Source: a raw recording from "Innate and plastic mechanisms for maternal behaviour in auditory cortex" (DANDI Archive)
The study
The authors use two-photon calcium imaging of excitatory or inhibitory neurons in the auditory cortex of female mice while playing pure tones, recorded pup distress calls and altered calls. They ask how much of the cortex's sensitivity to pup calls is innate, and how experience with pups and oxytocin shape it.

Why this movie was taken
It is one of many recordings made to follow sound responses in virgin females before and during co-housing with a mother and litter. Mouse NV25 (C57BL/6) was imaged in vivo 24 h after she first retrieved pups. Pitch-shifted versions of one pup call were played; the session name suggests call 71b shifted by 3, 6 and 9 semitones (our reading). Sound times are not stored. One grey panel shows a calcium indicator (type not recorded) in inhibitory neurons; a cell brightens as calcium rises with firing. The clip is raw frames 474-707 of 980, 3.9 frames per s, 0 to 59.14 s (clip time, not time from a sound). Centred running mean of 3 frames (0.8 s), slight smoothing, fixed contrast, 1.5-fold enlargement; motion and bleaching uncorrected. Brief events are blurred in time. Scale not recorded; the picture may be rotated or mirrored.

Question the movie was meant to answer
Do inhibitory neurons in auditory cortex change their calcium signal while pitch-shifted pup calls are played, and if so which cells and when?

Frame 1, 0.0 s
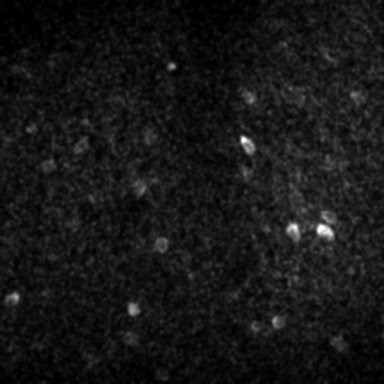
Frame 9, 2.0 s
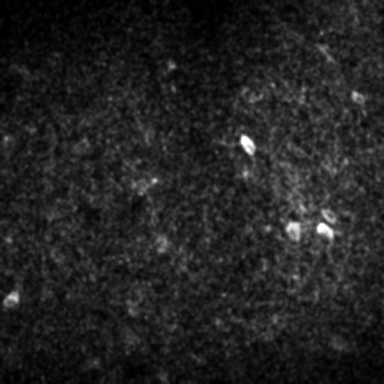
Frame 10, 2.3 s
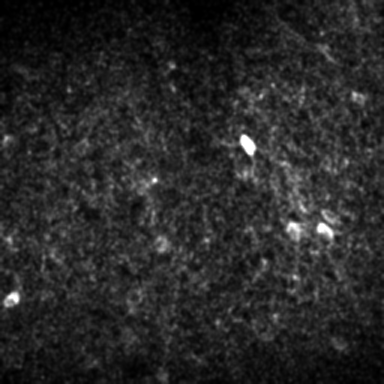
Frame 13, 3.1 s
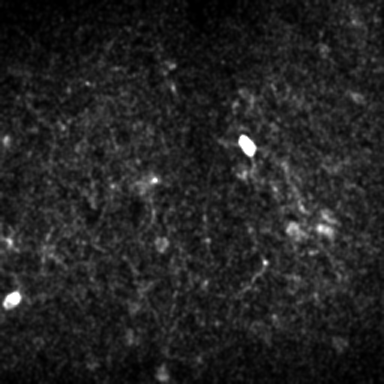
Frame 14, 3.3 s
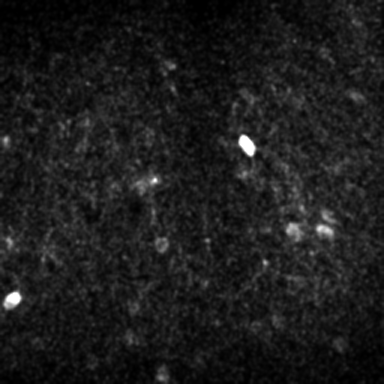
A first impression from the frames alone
The shared waves may repeat in threes: strong, solitary-side, weak, then again. In order, the six waves run: strong across the field (2.6 s); moderate with the solitary cell strong (12.8 s); weak (23.0 s); strong across the field (33.3 s); moderate with the solitary cell (43.5 s); solitary cell nearly silent (53.3 s). The noted solitary-cell peaks, about 3.5, 3.2, 1.4, 3.3 and 2.4 times rest and then almost no change, fit two passes through the same three conditions. So does the doubling of neurite signal only in the first and fourth waves, 120 frames apart. The session name suggests three pitch shifts (3, 6 and 9 semitones), so a fixed cycle of three sounds with different drive is a natural guess. It would turn the unexplained variation in wave size into tuning. The elongated cell breaks the pattern at 53.3 s, where it rises strongly. Two cycles are few, and the pattern was found after the fact.

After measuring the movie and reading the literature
Possible three-sound rhythm in inhibitory cells, unproven
Inhibitory cells and their fibres in a mouse's hearing cortex lit up about every ten seconds, and two of three kinds of response came back in matching form three beats later, but the third did not, so a fixed cycle of three sounds is possible but unproven.

The test that would settle this cannot be run: there is no playback log, and the excerpt holds only two passes. The order test that can be run stops at P=0.067, its floor. So the triplet is not established.

Inhibitory neurons and the fibres between them brighten together about every ten seconds. The first reader saw strong, moderate, weak, then again, and guessed three pitch-shifted calls in turn. The sizes are largely right: left neuropil rises by 1.36, 0.61, 0.28, 1.29, 0.51 and 0.41 of rest. Eleven of twelve wave-following regions are brightest at waves 1 and 4, but only seven of twelve obey the full order, and most other cells do not.

The beat is probably the sound clock. Waves 1-5 fall at raw frame 5 modulo 40, as do those of NV47; NV41 has one strong wave on that phase and no overall rhythm. That they are sound-driven is inferred.

Space says more than size. Two of three pairs repeat: waves 1 and 4 match (r 0.83) and 2 and 5 match (0.73) better than they match across (0.55-0.64). Masking bright somata or moving the windows keeps this. Waves 2 and 5 are left-sided, and share a pattern beyond a weaker version of the strong one (residual r 0.53), though part of it is a smooth gradient (0.30 without it) and wave 3 shares some.

The third pair fails: waves 3 and 6 match at 0.18. Wave 6 begins early in 8 of 13 regions and its map resembles no other. It may be a state event before the expected sound, which would explain the elongated cell's exception. But wave 3 is also early on the right, and discarding wave 6 is a decision after the fact.

Other mice do not support a strict rule. In NV47 waves three apart measured 0.72 and 0.24, then 0.86 and 0.70, and its maps favour lag 3 no more than lag 4; in NV41 the strong wave was followed three slots later by nothing. Random order or changing brain state would do this.

Averaging over three frames cannot make a 40-frame rhythm, but a short excerpt can make a chance triplet. The session name lists 6, 3 and 9 semitones, which is compatible with three sounds and silent on order. The source paper could not be opened. Selective responses to altered calls are known in rat cortex (PMC4073926), so a true result would be ordinary tuning in a new cell class and sound dimension. I put a strict cycle of three at about 35%. The log or the remaining 746 raw frames would decide.

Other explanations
1. State or gain variation, no pitch tuning (about 35%). For: off-clock event at 6.1 s (L 0.19, R 0.38); NV47 varies 3-fold; 2 and 5 share a smooth left-right gradient that weaker drive or state might give. Against: residual match of 2 and 5 after cubic gain (r 0.53).
2. Random or block-random order with real tuning (about 25%). For: NV47 and NV41 break the amplitude rule; 3-6 mismatch; the two strongest of six waves fall three apart by chance in 3 of 15 cases. Against: nothing decisive.
3. Fixed cycle of four. In NV25 waves 1 and 5 should match but are 0.93 vs 0.28 (under 5%). In NV47 lag 4 fits (0.72 vs 0.70, one pair), so it is not excluded for that mouse.
4. Dropped raw frames making wave 6 early: not excluded; would not explain its different map.
5. Motion, focus or display artefact (under 3%): small shifts, fixed contrast, same clock in NV47. The 3-frame mean blurs each event by under a second and the 59-s excerpt cannot create a 40-frame rhythm, but the excerpt does limit the test to two passes, so it could have produced an apparent triplet by chance.

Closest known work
Nearest opened: PMC4073926 (passages): rat A1 units respond reliably and selectively to natural and tempo-altered or reversed USVs over 100 repeats. Same: selective responses to altered calls. Differs: rat, electrophysiology, not pitch, not inhibitory cells.
PMC4697675 (opened): abstract saying local auditory-cortex populations fall near a few activity patterns that group sounds (citing Bathellier 2012, not opened). Same: few recurring patterns. Differs: model, not identified inhibitory cells.
PMC7677212 (source): could not be opened; abstract in the record reports inhibitory tuning to call tempo, sharpened by co-housing.
PMC4460767 (not opened; abstract): sensory responses of VIP interneurons in V1 and A1.
PMC13431271 and PMC8387235, opened at passages: only reference-list entries came back, not relevant.
Left as new, if true: differing left-sided and whole-field inhibitory patterns for pitch shifts of one call. This is unproven.

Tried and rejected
- Permuted wave order, amplitudes and maps: best P=0.067, the floor; with six waves some versions gave 0.133.
- Gain-only account of waves 2 and 5: not enough (residual r 0.53), but weakened to 0.30 by removing a smooth gradient.
- Earlier residual maps after removing the mean pattern: 1-4 0.08, 2-5 0.18; weak.
- Wave 6 as a repeat of the 6.1 s off-clock event: patterns differ (r -0.30).
- Fold over all 980 raw frames: not possible, only raw 474-707 available.
- Caveats: the bootstraps resample space, not trials; regions were chosen by eye; NV47 and NV41 use a 5-frame mean; wave 6 was judged off-clock after seeing that it failed.

